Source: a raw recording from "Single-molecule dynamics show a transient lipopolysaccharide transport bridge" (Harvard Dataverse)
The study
The authors label one subunit at a time (LptA, B, C, D or E) of the machine that carries LPS from the inner to the outer membrane, and follow single molecules by TIRF microscopy, which lights only the side of each cell next to the coverslip. Faster recordings serve tracking; slower ones serve spot lifetimes.

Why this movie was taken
It is one of several lifetime recordings of labelled LptC, the inner-membrane-anchored subunit, in untreated cells, collected so that many spots could be measured. The bacteria are inferred to be live Escherichia coli; strain, tag and dye are not given. Grey is labelled LptC; cell outlines are not shown. There is one panel and no recorded stimulus. It shows 150 frames, 0.50 s apart (0 to 74.8 s), the start of a 200 s recording. The spot-rich crop is 30.7 µm wide, at 0.080 µm per pixel after 2x enlargement. It was lightly smoothed, with a static background subtracted and fixed contrast; the brightest objects saturate. Bleaching and drift are uncorrected. Spots can also vanish by bleaching, blinking or leaving the lit zone, and some may be dye stuck to the glass.

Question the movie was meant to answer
How long do individual LptC spots stay visible in one place in untreated cells, and how do they move or change?

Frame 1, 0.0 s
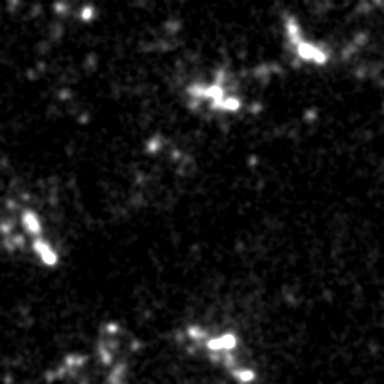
LptC belongs to the machine that carries newly made LPS to the surface of Gram-negative bacteria. From other work, the ATPase LptB powers LptF and LptG to pull LPS out of the inner membrane. LptC, anchored there by a single helix, passes it to LptA, whose jellyroll domains form a bridge across the periplasm to LptD and LptE in the outer membrane. An LptC molecule joined to a bridge should be held nearly still, whereas one outside a bridge should wander in the fluid inner membrane, probably fast enough to smear within a slow exposure. The time a spot stays put therefore reports how long LptC is held, capped by bleaching and blinking.

At the start, LptC is unevenly distributed. Several elongated groups, roughly 4 to 5 µm long, contain saturated, merging spots, as expected if many labelled molecules share one or two rod-shaped cells, although no outlines confirm this. Those groups are too crowded to count molecules. Between them lie isolated, dimmer, compact spots, better candidates for single LptC molecules, though some may be dye on the glass. Fainter haze around the groups could be mobile or out-of-focus LptC. One frame cannot yet separate held from moving molecules.

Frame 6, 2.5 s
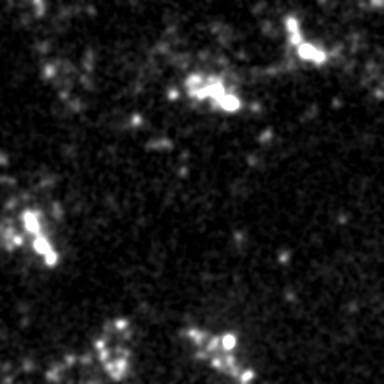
LptC now separates into two behaviours: some molecules keep their place for seconds, while others redistribute between half-second exposures. In the lower middle group, one very bright spot stays fixed throughout while its immediate neighbour dims within about a second, so adjacent signals have different lifetimes. The lower left group instead reshuffles its spots and haze in almost every frame, as expected of LptC diffusing in the inner membrane.

Between the crowded groups, a compact spot loses brightness by 1.0 s and gives way to a shifting smear up to about 2 µm long, probably LptC released from a held state, or bleaching that leaves other mobile molecules visible. About 2.5 µm away, left of the central group, another spot is faint at 1.0 s, sharp by 1.5 s and still fixed at 2.5 s. It could be LptC joining a bridge, but dye unblinking or sticking to glass would look the same. The saturated groups largely keep their shape, though saturation hides turnover within them.

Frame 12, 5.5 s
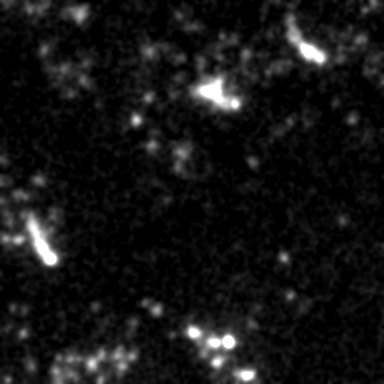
Molecules within one group now lose their fixed positions at different times, so LptC seems to be held locally rather than by a state shared along the cell. In the upper right group, two distinct spots persist through 3.5 s, then give way to a continuous, dimmer smear by 4.0 s, while the opposite end stays compact and saturated. This fits held LptC being released into the fluid inner membrane, although bleaching could simply expose mobile molecules already there. The left group makes a similar change by 5.5 s: its upper spot fades and spreads into a streak while its lower end stays saturated, so the saturated groups are less static than they first seemed.

The lower middle group does the reverse: several compact spots sharpen by 5.5 s beside its unchanged bright one, possibly newly held LptC. Beside the central group, a spot that is sharp from 2.5 to 3.5 s is gone by 4.0 s while a neighbour about 3.5 µm away stays fixed, arguing against drift. The unmoving spots in the emptier area could be either held LptC or dye on the glass.

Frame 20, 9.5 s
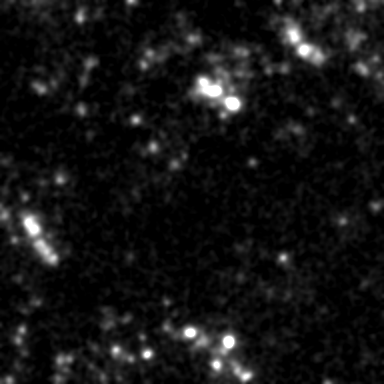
LptC keeps redistributing within individual groups, and the ends of a group behave separately. In the left group, the lower end stays saturated through 9.0 s, then dims sharply by 9.5 s. The upper end has already brightened by 8.0 to 9.0 s, so this is not a simple hand-off from one end to the other. Several molecules probably diffused away or bleached, although that end could also have tilted out of the lit zone. The upper right group makes a similar shift, as its former smear sharpens into a compact spot, possibly LptC held again.

In the lower middle group, one of the recently sharpened spots is gone by 7.0 s. Another blurs by 8.0 s and is compact again at 9.0 s, which could be blinking, rebinding or a different molecule. The brightest spot there still has not moved.

A lone spot in the empty area appears at 6.5 s, is brightest at 7.0 to 7.5 s, then falls to about a third within a second and stays faintly in place to 9.5 s. A drop to a steady lower level without spreading suits one of two dyes bleaching or leaving, probably on the glass, rather than LptC diffusing away.

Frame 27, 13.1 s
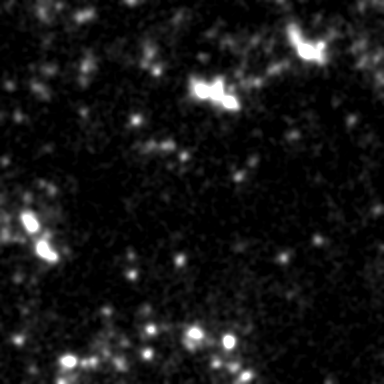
LptC continues to redistribute inside the crowded groups. In the left group, the end that had dimmed at 9.5 s is saturated again by 10.0 s, so bleaching, which I suggested earlier, cannot be the main cause; mobile LptC moving in and out, or blinking, fits better. That group then spreads into a beaded streak and gathers into two patches by 13.1 s, as though molecules stop at changing places along one cell.

Between the central and upper right groups, weak spots and streaks shift along a line about 4 µm long in nearly every frame, probably a sparsely labelled cell with mobile LptC.

At the lower left, a saturated spot appears amid haze by 12.0 s and stays, possibly several LptC molecules held together. The brightest lower middle spot has still not moved after 13 s, and about 6 µm west of it another bright spot appears at 11.1 s and holds.

Several fixed spots also appear in the empty area between 10 and 12 s. With no mobile haze around them, they are more likely dye landing on glass than bridge assembly, and could contaminate lifetime measurements.

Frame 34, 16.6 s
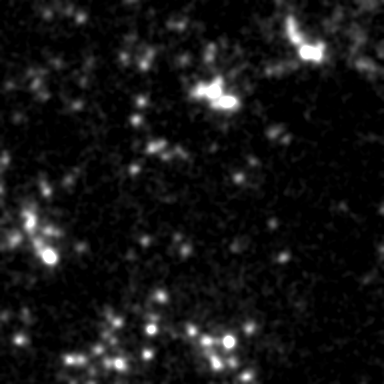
LptC now lets go and spreads in one group while staying held close by. In the lower middle group, a saturated patch widens into an arch by 13.6 to 14.1 s and breaks into dimmer spots and haze by 15.1 s, yet the brightest spot, about 3 µm away, has not moved. Spreading before dimming is not what bleaching alone would produce, so several LptC molecules probably left a shared site and diffused away. Compact spots there by 16.6 s could be some held again.

The left group again shifts its signal between ends: the lower end shrinks at 14.1 s, then recovers by 15.1 s as the upper end weakens, as expected if mobile LptC exchanges along a cell.

At the lower left, the saturated spot dims at 13.6 to 14.1 s, recovers, then splits in two, so several molecules probably share that place and separate. In the empty area, a second spot appears about 0.9 µm from a fixed one at 15.1 s, before the first has dimmed; the first is gone by 16.1 s. They are therefore probably two separate molecules rather than one that moved. Another spot vanishes within one exposure, consistent with bleaching or detachment.

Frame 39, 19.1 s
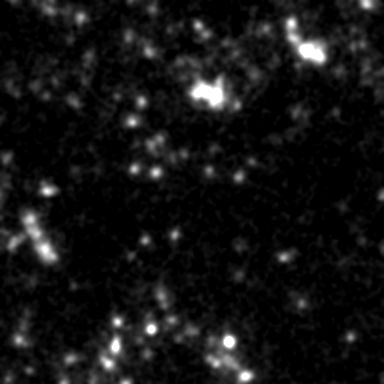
LptC now shifts along the central group. Its lower right end stays saturated through 17.6 s, fades at 18.1 s and is only a dim spot by 19.1 s, while the part about 2 µm away brightens. Loss at one end with gain at the other fits mobile molecules regathering within one cell better than bleaching alone, although blinking or separate molecules could mimic it.

Just below, a streak of LptC breaks into dim, shifting patches by 17.1 s. A spot about 2 µm away is faint at 18.1 s, sharp at 18.6 s and still fixed at 19.1 s. With mobile signal nearby, it may be LptC newly held, though dye landing on glass remains possible.

The left group loses its saturated end and spreads into a rod about 4 µm long, probably tracing one cell.

In the lower middle group, several compact spots I suggested were held again blur or vanish within 1 to 2 s, so any holding was brief. The brightest spot there remains fixed after 19 s.

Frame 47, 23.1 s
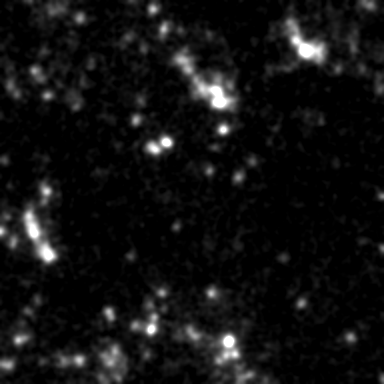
LptC now appears to pass from wandering to held. Just below the central group, the shifting haze seen through 20.6 s gathers into a compact spot by 21.1 s, which sharpens and stays in place through 23.1 s. A second spot settles about 1 µm away by 22.6 s. Haze giving way to fixed spots is what LptC capture by bridges would produce, more so than dye landing on glass, although a change in blinking or focus could mimic it. Closer to the group's lower edge, another bright spot appears at 22.6 s and is sharp by 23.1 s, with no haze seen gathering first.

The reverse happens beside the central group's upper end: a spot fixed from 20.6 to 21.6 s becomes a streak by 22.6 s, then a dim tail joined to the group, probably LptC released along a cell. The group's lower right end, nearly lost at 19.1 s, is saturated again by 20.1 s, supporting redistribution over bleaching.

A spot about 2 µm below the new pair is gone by 22.6 s, so any holding there lasted only seconds. The brightest lower middle spot has outlasted 23 s, while a saturated neighbour disperses by 22.6 s.

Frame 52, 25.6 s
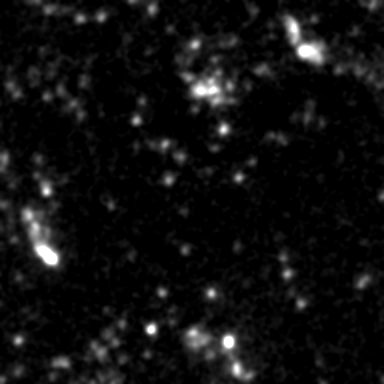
LptC held just below the central group lets go after only a few seconds. The pair of spots that formed by 22.6 s is joined by signal at 23.6 s, blurs into one patch by 24.6 s and leaves dim, scattered spots by 25.6 s. Release and diffusion would explain the blurring, though simultaneous loss could also mean that part of the cell tilted out of the lit zone. A compact spot 4 to 5 µm away stays sharp, arguing against general defocus. My capture reading at 23.1 s therefore holds only as a brief stop.

In the central group, the saturated lower right end dims after 24.1 s and is haze by 25.6 s, while the adjoining patch stays bright. In the left group, LptC probably shifts again: the upper part fades as the lower end strengthens.

West of the unmoved brightest lower middle spot, another dims at 25.1 s and returns in place at 25.6 s. Blinking is likeliest, and would split one long hold into two short lifetimes.

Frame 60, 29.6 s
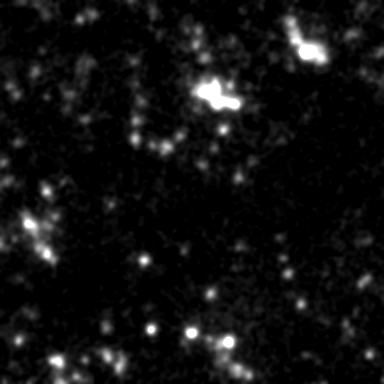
LptC becomes concentrated again in the central group. Its remaining bright patch disperses into haze at 26.1 s; the lower right end is then saturated by 27.1 s, and both parts are saturated from 28.1 s. A spot about 2 µm below keeps its place throughout, arguing against drift or refocusing. Recovery beyond the 25.6 s level rules out bleaching alone. Probably LptC diffuses in from unlit membrane and is slowed or held, although many dyes unblinking or the cell tilting toward the glass would look similar.

In the lower middle group, haze about 3 µm from the brightest spot nearly vanishes by 27.6 s, returns faintly, and is replaced by a compact, saturated spot at 29.1 s that is still there at 29.6 s, possibly LptC newly held. The brightest spot remains fixed after nearly 30 s.

The left group's lower end stays saturated through 28.1 s, then dims as the upper end brightens by 29.6 s, again suggesting exchange.

A new fixed spot in the emptier area at 29.1 s could be dye landing.

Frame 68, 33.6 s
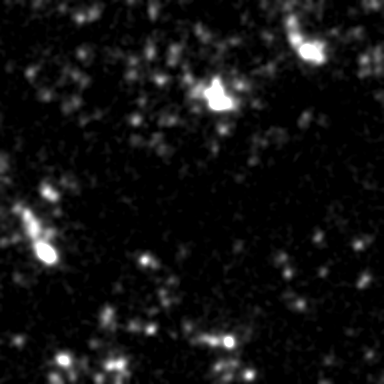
LptC gathers at one end of the left group. The signal is an even rod at 30.1 s, its lower end is saturated by 31.6 s, and that patch has enlarged by 33.1 s. The upper part still forms a bright streak, so this is more than a hand-off between ends. Mobile LptC probably also arrives from unlit membrane and is slowed or held there, though unblinking or a tilt toward the glass could add signal.

In the lower middle group, the possible capture I noted at 29.1 s was brief: the spot dims by 30.1 s and breaks into patches by 31.1 s, as expected if LptC was released. The brightest spot nearby has now stayed fixed for almost 34 s.

West of these, an isolated spot falls to under half its brightness by 30.6 s, stays faintly in the same place, and is fully back by 32.1 s. Blinking of one dye beside another that stays lit is most likely, so that molecule probably never left. Just below the central group, a fixed spot drops to about half within one or two exposures by 32.6 to 33.1 s and then holds steady without spreading, as if one of two dyes had bleached.

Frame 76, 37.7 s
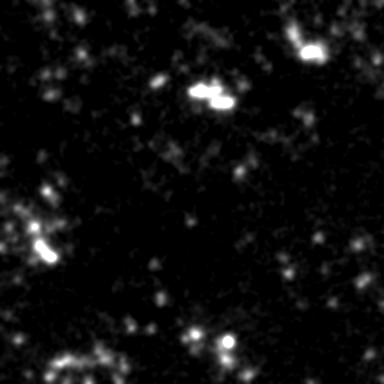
LptC stops only briefly in the sparse area about 5 to 6 µm below and to the left of the central group. Haze there gathers into a patch by 35.1 s and a compact spot by 35.6 s, then blurs by 37.1 s and is diffuse again at 37.7 s. This suits about a second of holding between spells of diffusion, though focus or blinking could contribute.

The central group breaks into smaller spots at 35.6 s but is saturated again by 36.1 s. Such a quick recovery excludes bleaching alone, leaving exchange of mobile LptC, blinking or tilt.

At the lower left, a saturated spot lengthens from 35.6 s and becomes a beaded arch about 6 µm long by 37.7 s, probably LptC dispersing, perhaps across more than one cell.

The spot below the central group, already halved, goes out within one exposure by 35.6 s. Two such steps fit two dyes bleaching one after the other, so its 13 s is a minimum for the hold. The isolated spot west of the lower middle group dims again at 37.1 s but remains faintly in place, as it did at 31 s, so blinking is more likely than release. The brightest lower middle spot still holds after nearly 38 s.

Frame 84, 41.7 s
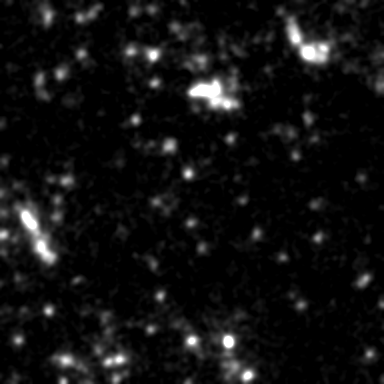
LptC is caught for about two and a half to three seconds, then released, just below and to the left of the central group. Haze there at 37.7 s gives way to a sharp spot by 38.2 s, which stays fixed through 40.7 s and is reduced to a faint trace by 41.2 s. A blurred patch about 1.5 µm away is seen beside it and remains afterward, so another mobile LptC probably shares that cell. Bleaching could also have ended the hold.

In the lower middle group, the spot just west of the brightest one spreads into haze by 38.2 s and is compact again by 40.2 s, about 0.6 µm from its old place. That shift favours movement and recapture, or a different molecule, over blinking. The isolated spot farther west, dim since 37.1 s, is fully bright again in the same place by 40.2 s, which is blinking rather than recapture. The brightest spot remains fixed near 42 s.

The left group strengthens at its upper end and weakens at its lower by 41.7 s, while the lower left arch breaks into separate patches, consistent with continued redistribution. A spot below the central group sharpens in place from 39.7 to 41.7 s; capture, unblinking and dye on glass all remain possible.

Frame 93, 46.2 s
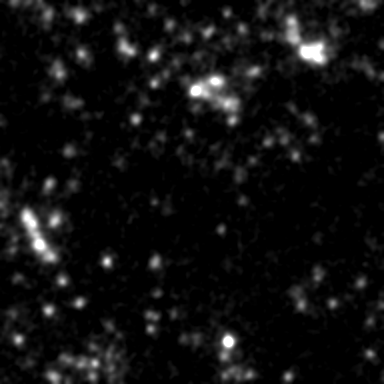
LptC abruptly thins out in the central group while some molecules there stay held. The group remains saturated through 45.2 s as its patches change shape, but by 46.2 s it is reduced to two compact spots and a dimmer patch. A spot at its lower edge, seen by 43.2 s, keeps its place through this loss. Many dyes would rarely bleach within the same second, so mobile LptC probably spread into unlit membrane, or part of the cell tilted away. The upper right group stays saturated, arguing against general defocus.

The sharpening spot I noted below the central group dims in place at 42.2 s and is gone by 43.2 s, so any hold was brief.

In the lower middle group, LptC stops for at least a second about 1.7 µm below the brightest spot: a compact spot there from 44.2 to 45.2 s has dispersed or dimmed by 46.2 s. The brightest spot has not moved after 46 s, perhaps a long-held cluster or dye on glass. The lower left signal breaks into a diffuse, beaded patch, consistent with release.

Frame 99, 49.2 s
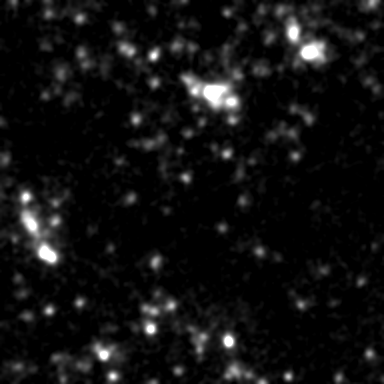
LptC regathers in the central group, so the thinning at 46.2 s was a brief redistribution. Its middle and lower parts are saturated by 47.2 s and merge into a large patch by 48.7 s, while the compact spot at the left end weakens after 47.2 s. Mobile LptC probably returns from unlit membrane. The spot at the group's lower edge keeps its place through both loss and recovery, making a tilt of the whole group less likely, though it may sit on another cell.

About 5 µm below, two spots roughly 0.8 µm apart appear by 46.7 s and stay put; one is gone by 49.2 s and the other persists, so any holds there end independently.

A much longer stay ends as well: an isolated spot about 7 µm below the left group, in place since 9.5 s, goes out between 46.2 and 47.2 s without spreading. Its 37 s could be a long hold ended by bleaching, or dye on the glass.

In the left group, LptC separates from a continuous rod into two patches by 47.7 s, with a third spot at the upper end by 49.2 s. East of it, a lone spot vanishes between 48.2 and 48.7 s without spreading, best explained by bleaching or detachment. The brightest lower middle spot remains fixed.

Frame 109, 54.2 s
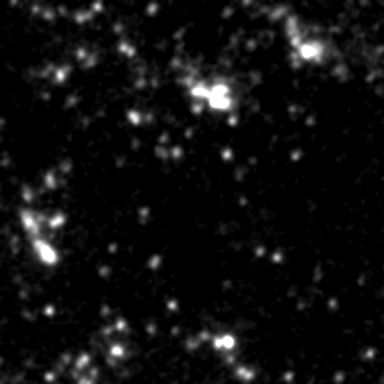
LptC keeps exchanging inside the central group without thinning out as it did at 46.2 s. Its lower right spot fades by 50.2 s as the left side brightens; the signal gathers into one patch by 51.7 s, then forms a saturated left arm and two lobes by 54.2 s. The edge spot and another about 5 µm below the group stay fixed throughout; the latter has now lasted over 7 s, so local holding can outlive the reshuffling.

In the lower middle group, LptC probably moves between brief stops. A compact spot about 1.9 µm west of the brightest one at 52.7 to 53.2 s is replaced at 54.2 s by one only about 0.9 µm away, though they may be different molecules. The brightest spot stays fixed. Farther west, the spot present since 11 s is saturated through 52.7 s, then falls by 53.7 s to the same steady lower level it reached at 31 and 37 s, so another blink of one of two dyes is likelier than loss of LptC.

At the lower left, LptC disperses into haze by 50.2 s and is compact at 50.7 s and again by 54.2 s, about 1 µm from its former site, favouring movement over blinking.

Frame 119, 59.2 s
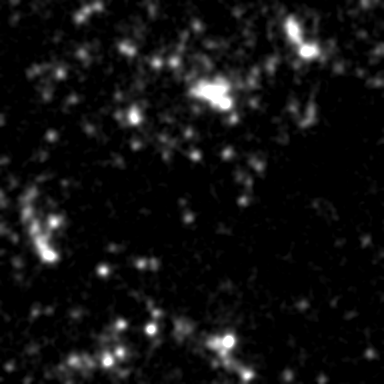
LptC accumulates at a second place in the upper right group, at first without leaving the first. The dim streak beside the saturated end brightens by 55.2 s, is saturated by 56.7 s and remains so at 59.2 s, while the original end keeps its brightness through 58.2 s and weakens only from 58.7 s. Gain without matching loss suggests mobile LptC arriving from unlit membrane and being slowed there, although unblinking or tilt toward the glass could contribute; the later loss may be exchange between the two places.

The left group does the opposite: its saturated lower end shrinks after 58.2 s, leaving a curved streak over 4 µm long, probably LptC spreading along a cell.

Just west of the brightest lower middle spot, LptC is compact at 55.2 s, hazy at 56.7 s, compact at 57.7 s and hazy again by 58.2 s, consistent with repeated stops of about a second or with blinking. The brightest spot stays fixed, as do the central group's edge spot, now past 15 s, and the one below it.

In the empty area, two neighbouring spots disappear separately without spreading, by 57.2 and 58.7 s, which suits bleaching or dye detachment better than release.

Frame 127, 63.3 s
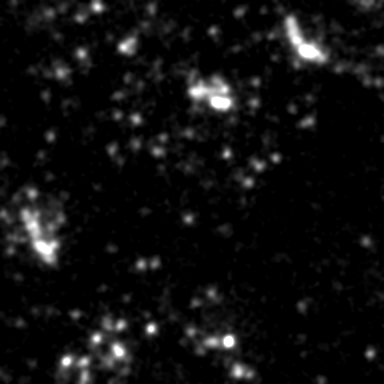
LptC holds one place below the central group while its brightness changes, and a longer hold nearby ends. A faint spot there at 59.7 s brightens more than twofold by 60.7 s and stays bright to about 62 s, then falls back by 62.8 s to its former level in the same place. The faint emitter never leaves, so a second dye switching on, or another molecule caught there for about two seconds, fits better than a single capture and release. The group's edge spot, in place since 43.2 s, is almost gone at 63.3 s. Its nearly 20 s is a plausible long bridge hold, possibly cut short by bleaching.

In the central group, LptC leaves the upper part, which breaks into an arch of haze and small spots by 61.2 s, while the lower right stays saturated. The upper right group's lower end enlarges by 61.7 s as its upper arm dims, again suggesting exchange.

In the emptier area, a bright fixed spot vanishes between 61.2 and 61.7 s without spreading, while a neighbouring pair persists; bleaching or detachment fits best. The brightest lower middle spot remains fixed after 63 s.

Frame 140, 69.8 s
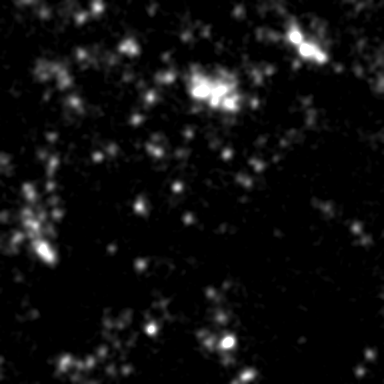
LptC at the lower left loses most of its held population over a few seconds. Its compact spots change position and number from 63.3 to 66.3 s, then give way to haze by 67.8 s and remain mostly dim at 69.8 s. Changing positions before the loss suggest release into the membrane, although some bleaching or tilt is possible. A bright spot about 3 µm away stays sharp at the end, arguing against general defocus. That spot itself dims at 63.8 s and recovers in place by 64.8 s, most likely blinking that would split one lifetime into two.

The central group breaks into smaller spots by 66.3 s, then broadens and saturates again by 69.8 s, again favouring exchange. The left group loses its upper concentration while its lower end persists.

The spot about 5 µm below the central group has lasted 23 s, a plausible long hold. In the emptier area, two spots appear by 66.8 and 68.3 s without surrounding haze, probably dye landing, while one member of the older pair disappears. The brightest lower middle spot remains fixed.

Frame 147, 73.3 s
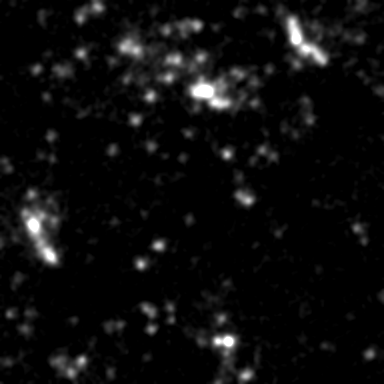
LptC in the cell-like groups again exchanges between brief stops. In the central group, two saturated lobes at 70.8 s become two short streaks by 72.3 s, and by 73.3 s most signal is in one patch. The left group regains an upper concentration about 3 µm from its persistent lower end. The upper right group shifts the other way between its arms from 72.3 to 73.3 s, all consistent with mobile LptC.

In the lower middle group, a compact spot re-forms about 0.9 µm west of the brightest one, roughly where LptC stopped at 54 to 58 s. Repeated capture at one site is possible, perhaps at a surviving bridge, but so is a blinking dye. The brightest spot stays fixed, while the long-lived spot farther west drops again to its dim level from 71.8 s without moving.

The long hold below the central group now exceeds 26 s. About 5 µm from it, another spot nearly vanishes at 70.3 s, returns in place by 71.3 s and is gone by 72.8 s: blinking, then probably bleaching or detachment.

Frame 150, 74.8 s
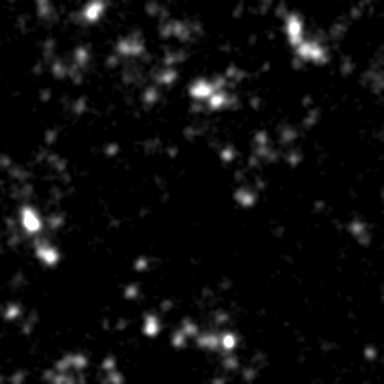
LptC in the left group separates from a continuous rod into two patches about 3 µm apart by 74.3 s, probably as mobile molecules gather at separate places in one cell. The central group meanwhile divides into two lobes.

West of the lower middle group, the spot that dimmed at 71.8 s is fully bright again by 73.8 s in exactly the place it has held since 11 s, which is blinking rather than a new capture. The spot re-formed beside the brightest one blurs by 73.8 s, another brief stop. In the emptier area, a recently arrived spot dims sharply between 73.8 and 74.3 s and is gone by the end without spreading, which suits bleaching or detachment.

One of the longest stays ends here: the spot left of the central group, in place since 1.5 s apart from a dip near 22 s, is gone by 74.3 s after some 72 s. The hold below the central group, now about 28 s, dims at 74.3 s and recovers in place, so blinking could split it. Fixed positions thus range from about a second to the full 75 s of the brightest spot; the longest may be dye on the glass or clusters rather than single bridges.

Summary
From other work, LptC is anchored in the inner membrane and passes LPS from the LptB-driven extractor to LptA, which bridges to LptD and LptE in the outer membrane (PMC9972910). LptC in a bridge should stay put, while free LptC should wander. Here, LptC mostly seemed to alternate between brief stops and movement within groups that probably each mark one or two cells, while isolated spots often stayed fixed far longer.

The left group repeatedly changed from a rod to separate patches, with its ends varying independently (9.5 to 16.6 s, 33.6 s, 74.3 s). The central group thinned to small spots at 46.2 s and was saturated again by 47.2 s, so bleaching alone cannot explain the loss. The groups rose and fell largely independently, which argues against a field-wide focus change. Haze became spots and spots became haze elsewhere, as capture and release would produce (21.1 to 25.6 s, 37.7 to 41.2 s).

More than ten positions lasted 20 s or longer. Examples are about 72 s left of the central group, 64 s west of the lower middle group with repeated blinks, 37 s below the left group, and all 75 s at the brightest lower middle spot.

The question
Partly answered. Many resolvable spots kept their place for about 1 to 5 s (2.5 to 3.5 s, 18.6 to 22.1 s, 38.2 to 40.7 s). A substantial minority lasted 20 s or more (1.5 to 73.3 s, 9.5 to 46.2 s, 43.2 to 62.8 s), and several were still present at the end (from 11.1, 27.6 and 46.7 s), so their full lifetimes are unknown. Some short stops ended by blurring or spreading, suggesting release. The long ones mostly ended within an exposure or two without spreading, suggesting bleaching or detachment; one went out in two steps (32.6 and 35.6 s), as two dyes would. Others dimmed and returned in place (30.1 to 32.1 s, 53.2 to 58.7 s, 70.3 to 71.3 s).

These are apparent lifetimes, not bridge lifetimes. Blinking splits holds, bleaching shortens them, saturation hides turnover, and dye on glass adds false ones. That last problem is probably large: the spots countable in the emptier area roughly doubled in the first 30 s while the crowded groups dimmed overall. Half-second exposures blur mobile LptC, so its diffusion cannot be measured here.

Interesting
1. Spots differ in how they last. Near and inside the cell-like groups, LptC stops for seconds and then spreads; isolated spots appear abruptly, stay for tens of seconds and go out in steps. The first may be LptC on cells and the second mainly dye on glass, but long bridge holds could also look like the second. Confidence is moderate for the difference, low for cause. Cell outlines, and an untagged strain given the same dye, would test it.

2. Much of the central group's LptC signal disappears and returns within seconds (45.2 to 48.7 s), and the left group regathers at two sites about 3 µm apart (0, 13.1, 36.1, 74.8 s). Exchange with unlit membrane and lasting bridge sites are possible, but so are cell motion and cell geometry. Confidence is low. An inert membrane protein in a second colour should fluctuate too if the cell moves; imaging LptD would show whether bridges mark the sites.

3. A few groups are far brighter than the sparse, shifting signal nearby. Cells may differ in LptC level, dye uptake or envelope integrity. Confidence is moderate that labelling differs, low on why. Cell outlines, a viability stain and an untagged control would separate these.

